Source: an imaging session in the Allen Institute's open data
# In a resting mouse, visual cortex jumps into activity while an image is missing

When a picture flashes at a steady beat and one flash is left out, activity in mouse visual cortex climbs through the gap. Averaged over trials, the climb is a smooth ramp that looks like growing expectation. This session shows what can lie beneath that average, because it followed 2,319 neurons at once in a mouse that hardly ran and soon did little work.

Flashes often left the local network in a brief lull. When the next flash failed to come, the network jumped back to activity as a body, at a different moment each time, and became more active than it usually was during the picture. While the mouse rested, the ramp was largely the average of these jumps. Through all of this the same population reported which image was on the screen, and whether it had changed, long after the mouse had given up answering.

## The circuit and the experiment

Primary visual cortex receives its main input from the thalamus in layer 4, which drives layer 2/3 above it. Layer 1, at the surface, holds a few inhibitory neurons among fibres from other brain regions. All these layers also carry activity that depends on arousal and movement.

The mouse, a four-month-old female, made the calcium indicator jGCaMP8s in excitatory and inhibitory neurons alike. The indicator was tethered to ribosomes, which concentrates it in cell bodies. Eight planes, 400 µm wide and 38 to 324 µm deep, were each imaged 9.5 times a second. They run from layer 1 to roughly the top of layer 4. Activity is given as ΔF/F, the percentage rise in fluorescence over baseline, or as firing inferred from it.

The mouse had reached the stage of training that uses eight familiar photographs. One image flashed for 0.25 s every 0.75 s, and a lick within 0.75 s of a change of image earned water. On 168 occasions a flash was omitted. Five minutes of grey screen came before and after the hour-long task, and a short film ended the session.

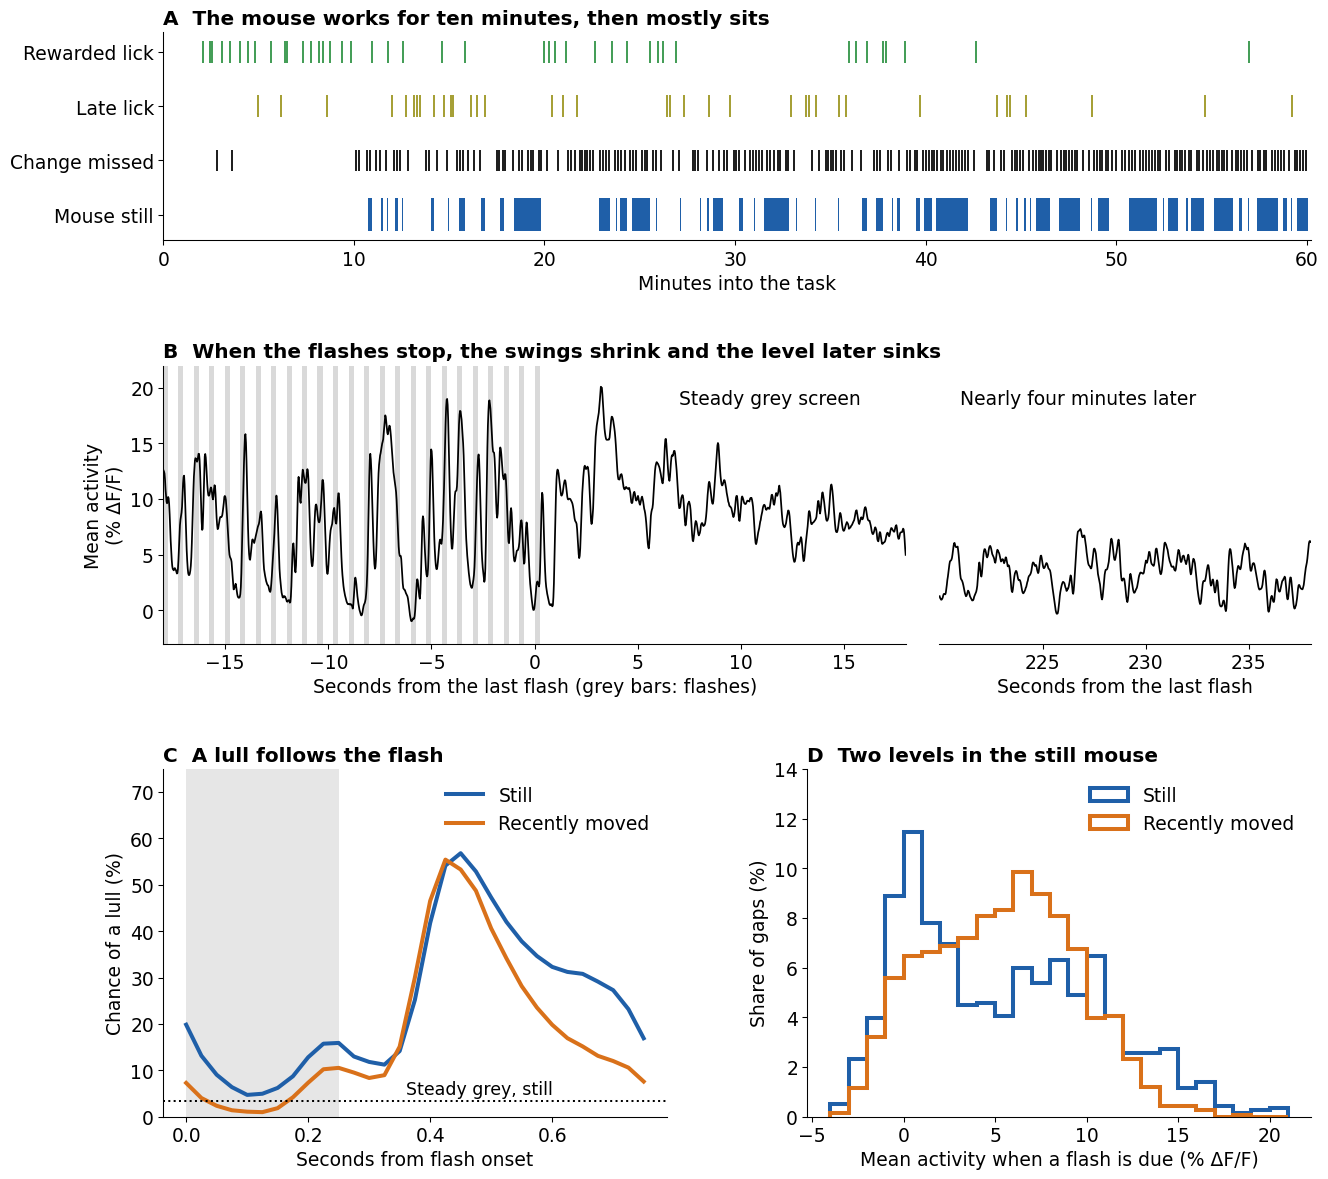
The mouse caught 18 of 23 changes in the first ten minutes, when it also licked at about one repeat in five, but only 2 of 117 in the last twenty (panel A). Overall it caught 42 of 299 and licked just too late for another 37. It ran faster than 5 cm/s for only 1% of the task. Below, "still" means no lick or wheel movement for ten seconds, which held for 35% of flashes. "Recently moved" means within five seconds.

## 1. Flashes often leave the network in a lull

On average, about 4% of neurons showed inferred firing in any imaging frame. Just after a flash that share often fell below 1%, which is what "lull" means here. The chance of a lull peaked at about 55%, some 0.2 s after the image vanished (panel C). The timing is firm, but the peak ranges from about 10% to 70% depending on how faint a signal counts as firing. Lulls were equally likely to begin in either behavioural state, but they lingered in the still mouse. Just before the next flash, 27% of gaps were in a lull during stillness, against 11% after recent movement.

The still cortex had two preferred levels. When the next flash was due, mean activity sat either near 1% or near 9% ΔF/F, less often in between (panel D). Every image was followed by both low and high activity, although only three of the eight gave two clear peaks when taken singly.

Rest alone did not produce this pattern. Lulls filled 22% of still time in the last five minutes of the task, but only 3% of still time on the grey screen that followed. The size of that contrast is uncertain. A second way of inferring firing made it about threefold, and fluorescence itself was just as often low on the grey screen, dropping below 1% ΔF/F about a tenth of the time in both. What clearly distinguished the flashed cortex was that it swung quickly, all together, and twice as widely as on the settled grey screen (panel B).

The two levels resemble the up and down states of resting cortex, whose transitions are controlled by parvalbumin and somatostatin interneurons (Zucca and colleagues, 2017). A plausible mechanism is that each flash recruits inhibition and tires excitatory synapses, so that activity collapses when the image goes off. Membrane voltage was not recorded, so the resemblance remains an interpretation.

## 2. The omission ramp is built from jumps

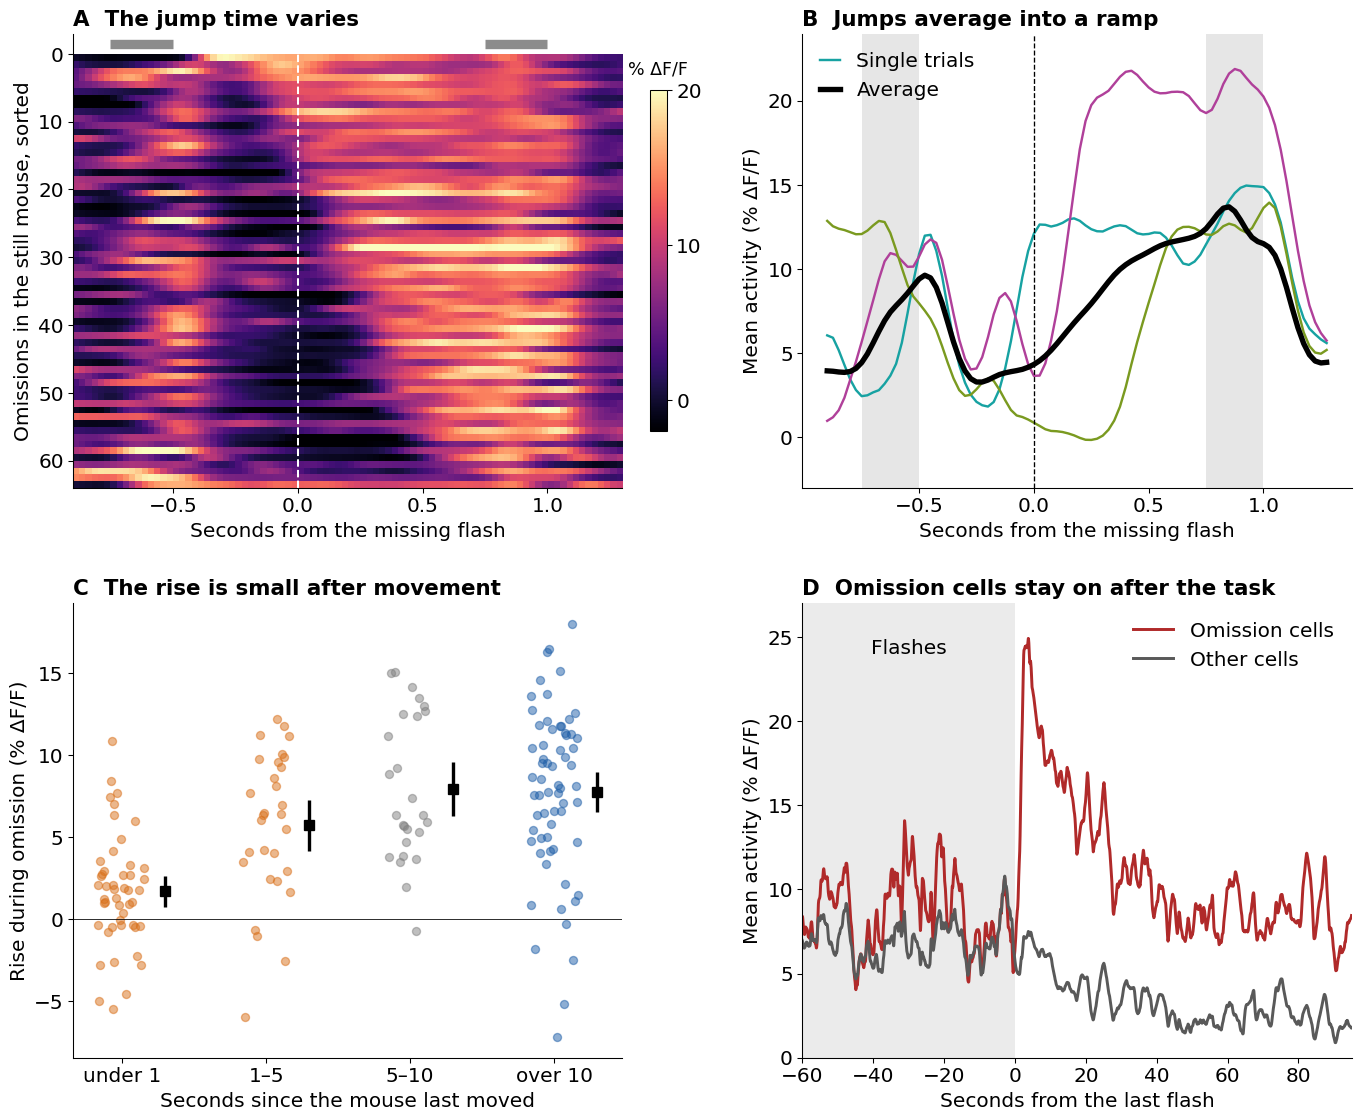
Omissions raised the activity of 723 neurons (31%) above its level in an ordinary gap, and lowered it in 1.5%. Ordinary flashes treated as omissions yielded only two or three such cells at most. In the still mouse, mean activity late in an omission reached 11.4% ΔF/F, above the 8.8% peak for a repeated image.

The average rise took 0.55 s, but single trials looked different (panels A and B). Activity rose clearly in 56 of the 64 omissions during stillness, with a median rise time of 0.23 s. Seventy percent of these rises were over within 0.3 s. A true ramp with equally large random fluctuations would have given about 30 to 50%. Fluorescence then held a plateau, while inferred firing eased by a third to a half after its opening burst.

The jump was shared across the population. Trials in panel A are ordered by the jump time in one half of the cells and show the activity of the other half. Neurons from 81 to 324 µm deep jumped within the same imaging frame. The wheel moved around only one of the 56 jumps.

The jumps kept poor time. The central 80% were scattered from 0.1 s before the flash was due to 0.5 s after. Fifteen came before it was due, when nothing had yet gone missing. This fits a network that escapes from a lull after a variable delay better than one that detects a broken prediction.

The size of the rise followed behavioural state (panel C). It averaged 7.8% ΔF/F in the still mouse, 5.8% one to five seconds after a movement, and 1.7% within a second of one. After movement the network both started higher and ended lower, and its rises were more gradual. The effect of stillness held after allowing for image and time in the session.

Earlier work on this task found ramps in inhibitory VIP cells (Garrett and colleagues, 2020). Electrode recordings showed linear ramps that pass through the expected flash time without a break (Nitzan and Buzsáki, 2025). The mice in that second study ran at about 39 cm/s. This session agrees that the expected moment is not special, and adds that in a resting animal the ramp can be largely a product of averaging. It does not show that running mice have jumps too.

## 3. Omission cells are also active in other pauses

The cells recruited by an omission overlapped with those that joined bursts in ordinary gaps between flashes. Across neurons the two patterns correlated at 0.62. The omission pattern was unrelated to what the average image added to ongoing activity (−0.06), although most omission cells also responded to some image.

The end of the task supplied one very long omission. The omission cells rose from 8.8% to 20% ΔF/F in the first ten seconds, while the other neurons stayed near 6 to 7% (panel D). Both groups then faded with a time constant of about 20 s, the omission cells to roughly their task level and the others to about 2%. The mouse neither licked nor ran. This happened only once, but it suggests that the flashes hold the omission cells down, and that they overshoot when released, before the whole network slowly settles.

Omission activity was not wholly blind to context. It identified the preceding image on 57% of held-out omissions, where chance is one in eight. Inferred firing, which discounts leftover calcium, gave about a third. However, the cells tuned to the missing image did not act out its arrival. Among 266 sharply tuned neurons, activity was 14% ΔF/F when their own image was omitted and 10% when another was. A real flash of their image gave 47%, and no peak appeared at the expected time. A fading trace of the last image could explain this, though a weak prediction cannot be excluded.

## 4. The cortex registers changes that the mouse ignores

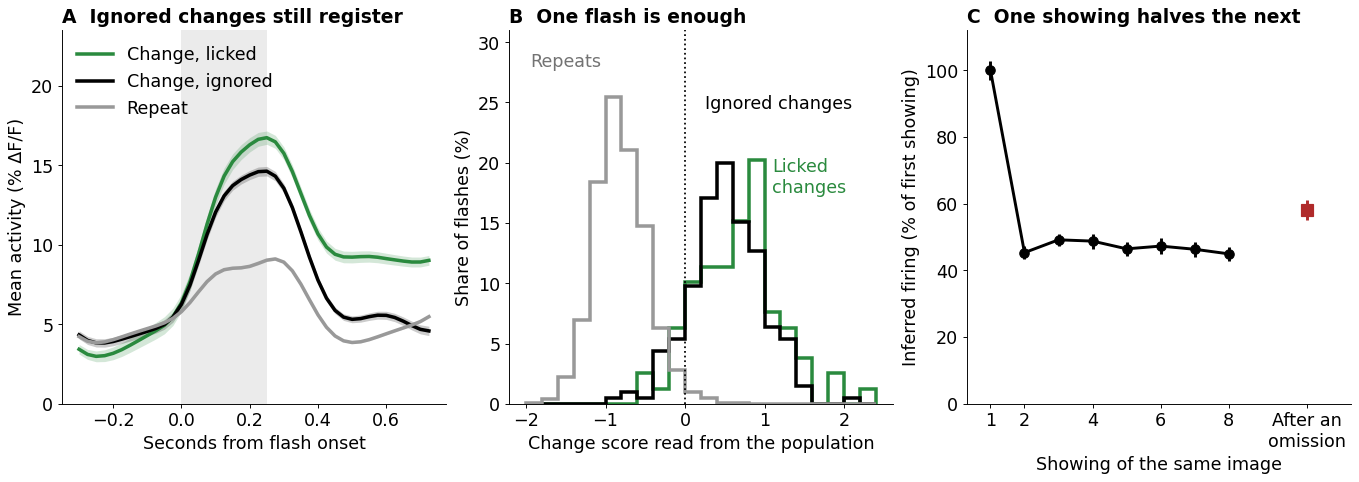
The lulls and jumps did not obscure the pictures. A linear readout of the population named the image correctly on all 3,467 held-out flashes tested, whatever the mouse was doing. A changed image evoked 2.4 times the response to a repeated one.

That change signal outlasted the mouse's interest (panels A and B). From the first quarter second of activity, a readout detected 90% of the 79 changes followed by a lick, timely or late. It detected 88% of the 205 changes followed by no lick for three seconds, and it mistook only 1.6% of repeats for changes. In the last twenty minutes it still found 86% of the ignored changes.

The cortex was not entirely indifferent to the outcome. Its early response was about 20% larger before a lick, 10.9% against 9.1% ΔF/F. The difference survived allowance for image, time and stillness, and it remained on trials where the wheel had not yet moved. Activity just before the change did not predict the outcome.

Most misses therefore cannot be blamed on missing information in this patch of cortex. The likelier cause lies downstream, in motivation or in the link from seeing to licking. The extra 20% could either help to trigger the lick or reflect its preparation.

## 5. One flash halves the next response, and a pause partly restores it

Neurons driven by an image fired only 45% as much on its second showing as on its first (panel C). Further repeats added almost nothing, and late repeats averaged 44%. Of the 1,792 cells driven by a changed or repeated image, 49% weakened reliably with repetition and just 2% strengthened. The circuit thus needs a single flash to mark an image as recently seen.

An omission lengthens the grey gap from 0.5 to 1.25 s. After one, firing recovered to 58%. That figure includes firing carried over from the omission, but the part of the response specific to the image also recovered, from about 40% to about 60%. The returning image therefore looked slightly new, and the mouse behaved accordingly. It licked after 19 of 133 returning images, where ordinary repeats at matched times and states predicted six. The omission itself drew no clear excess of licks.

Hu and colleagues (2021) described the same behavioural error and reproduced it with a model built on depressing synapses. Fast depression with recovery over seconds would explain both the change signal and the false alarms here. The recording cannot say whether the adaptation arises in these cells or is inherited from their inputs.

## 6. Image responses are weakest near the surface

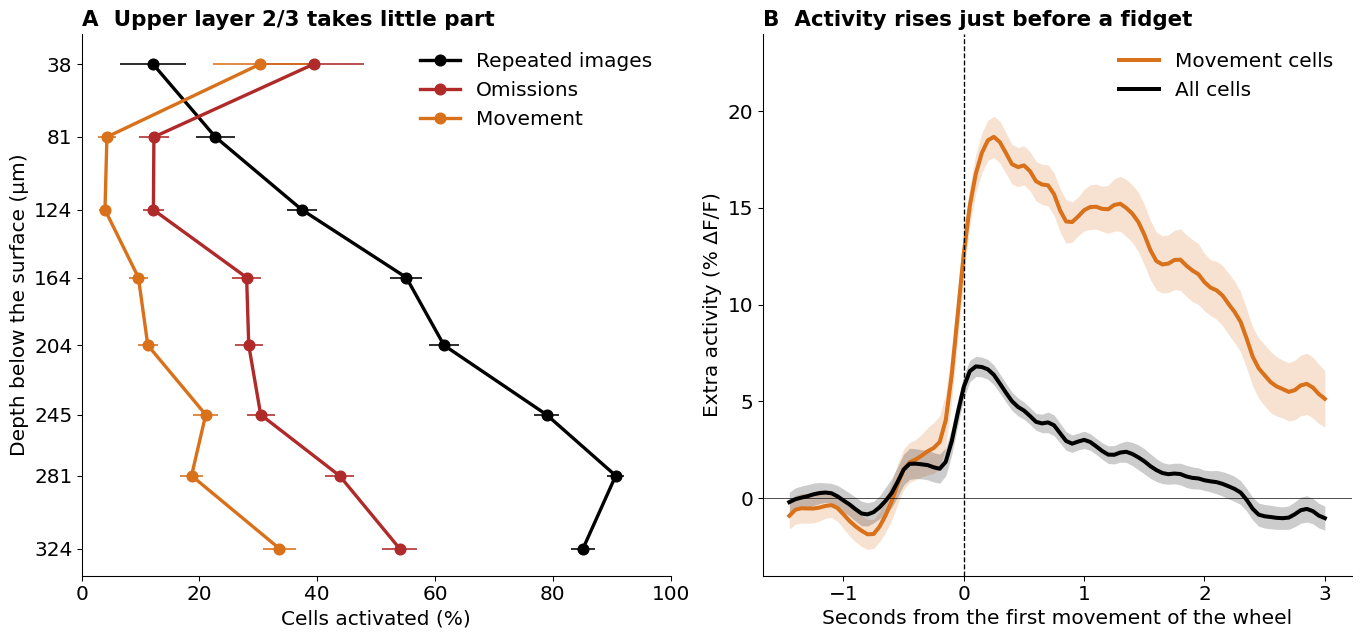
Depth predicted how strongly a neuron took part (panel A). At least one repeated image drove a response above 5% ΔF/F in 33% of cells at 81–124 µm, 66% at 164–245 µm and 88% at 281–324 µm. Omission cells followed the same gradient, at 12%, 29% and 48%. Poor visibility does not explain this, because the shallow cells had less noise. Nor does stray light from neighbours: with all signal shared with the surrounding tissue removed, image responses still rose from 35% to 83% of cells.

Much of the gradient lay in the size of the response. Counting weak but reliable responses too, images drove 66%, 92% and 96% of cells at the three depths. The median response to a cell's best image grew from 3% ΔF/F in the shallow group to 14% in the deep one.

Only 141 neurons (6%, or 11% with a stricter test for the film) had no clear response to repeats, changes, omissions or the film. They made up 20% of upper layer 2/3, but just 2 of the 707 deepest cells. About a third of them still had a faint, repeatable response to an image. Most were demonstrably alive, since 84% produced at least ten large calcium transients, though at only about a seventh of the rate of image-driven cells. Only two of them followed movement.

Responses to gratings are known to become larger and more common with depth (O'Herron and colleagues, 2020), and here the gradient extends to familiar photographs and to their absence. Cells near the thalamic input may respond to almost anything, while the uppermost cells may need a more exact stimulus than this small set offered.

Layer 1 continued the trend for repeated images but broke it for omissions and movement. Of its 33 cells, presumably interneurons, only 4 responded strongly to repeated images. Yet 17 responded to changes, 13 to omissions and 10 to movement. The sample is small, but these cells favoured interruptions over the routine picture, as might be expected of neurons that sit among long-range inputs.

## 7. A subset of neurons starts before the mouse stirs

The mouse broke its rest with 43 spontaneous fidgets that were well clear of any change or omission. These activated 357 neurons (15%) and suppressed 27. About 60% of the fidgets led on to a lick, but the cells responded about as much without one. Movement cells made up 4% of upper layer 2/3 and 25% of the two deepest planes.

Their activity climbed steeply from about 0.1 s before the wheel first turned, peaked 0.25 s after, and faded over about three seconds (panel B). The early rise appeared on fidgets that were not used to pick the cells, and it preceded the signs of tissue motion at the edge of the image. The same cells also rose with movements on the plain grey screen. The lead is only about one imaging frame, and a twitch of the face or eyes could have come earlier still. The likely source is an arousal or motor-related input arriving with the command to move.

The body also moved well ahead of the tongue. When the mouse answered a change from rest, the wheel stirred at a median of 0.24 s and the first lick came at 0.75 s. Cortical activity just before a lick is therefore mostly activity during a movement.

Of the movement cells, 57% were also omission cells, against 38% of neurons at the same depths. These shared cells were already active after a movement, but that explains only part of why omissions then added so little. The other omission cells started from their usual level and still rose by only 7% ΔF/F, against 19% in stillness. The state that accompanies movement seems to damp the jump itself.

## What this circuit appears to do

In this one mouse, upper visual cortex carried two kinds of activity. Image-tuned cells signalled what was on the screen and, through rapid adaptation, whether it was new. They did so nearly regardless of the animal's effort. Alongside that ran a collective background, strongest in the deeper planes, which flashes interrupted and pauses brought back, and which shared many of its cells with the response to movement.

The best guess is that most of the omission response here is that background rebounding, well above the level it keeps on a steady grey screen. If so, jump times should follow the end of the last flash even when flashes are irregular and nothing can be predicted. This session had only one rhythm and no pupil measurement, so it could not make that test or tell calm wakefulness from drowsiness.

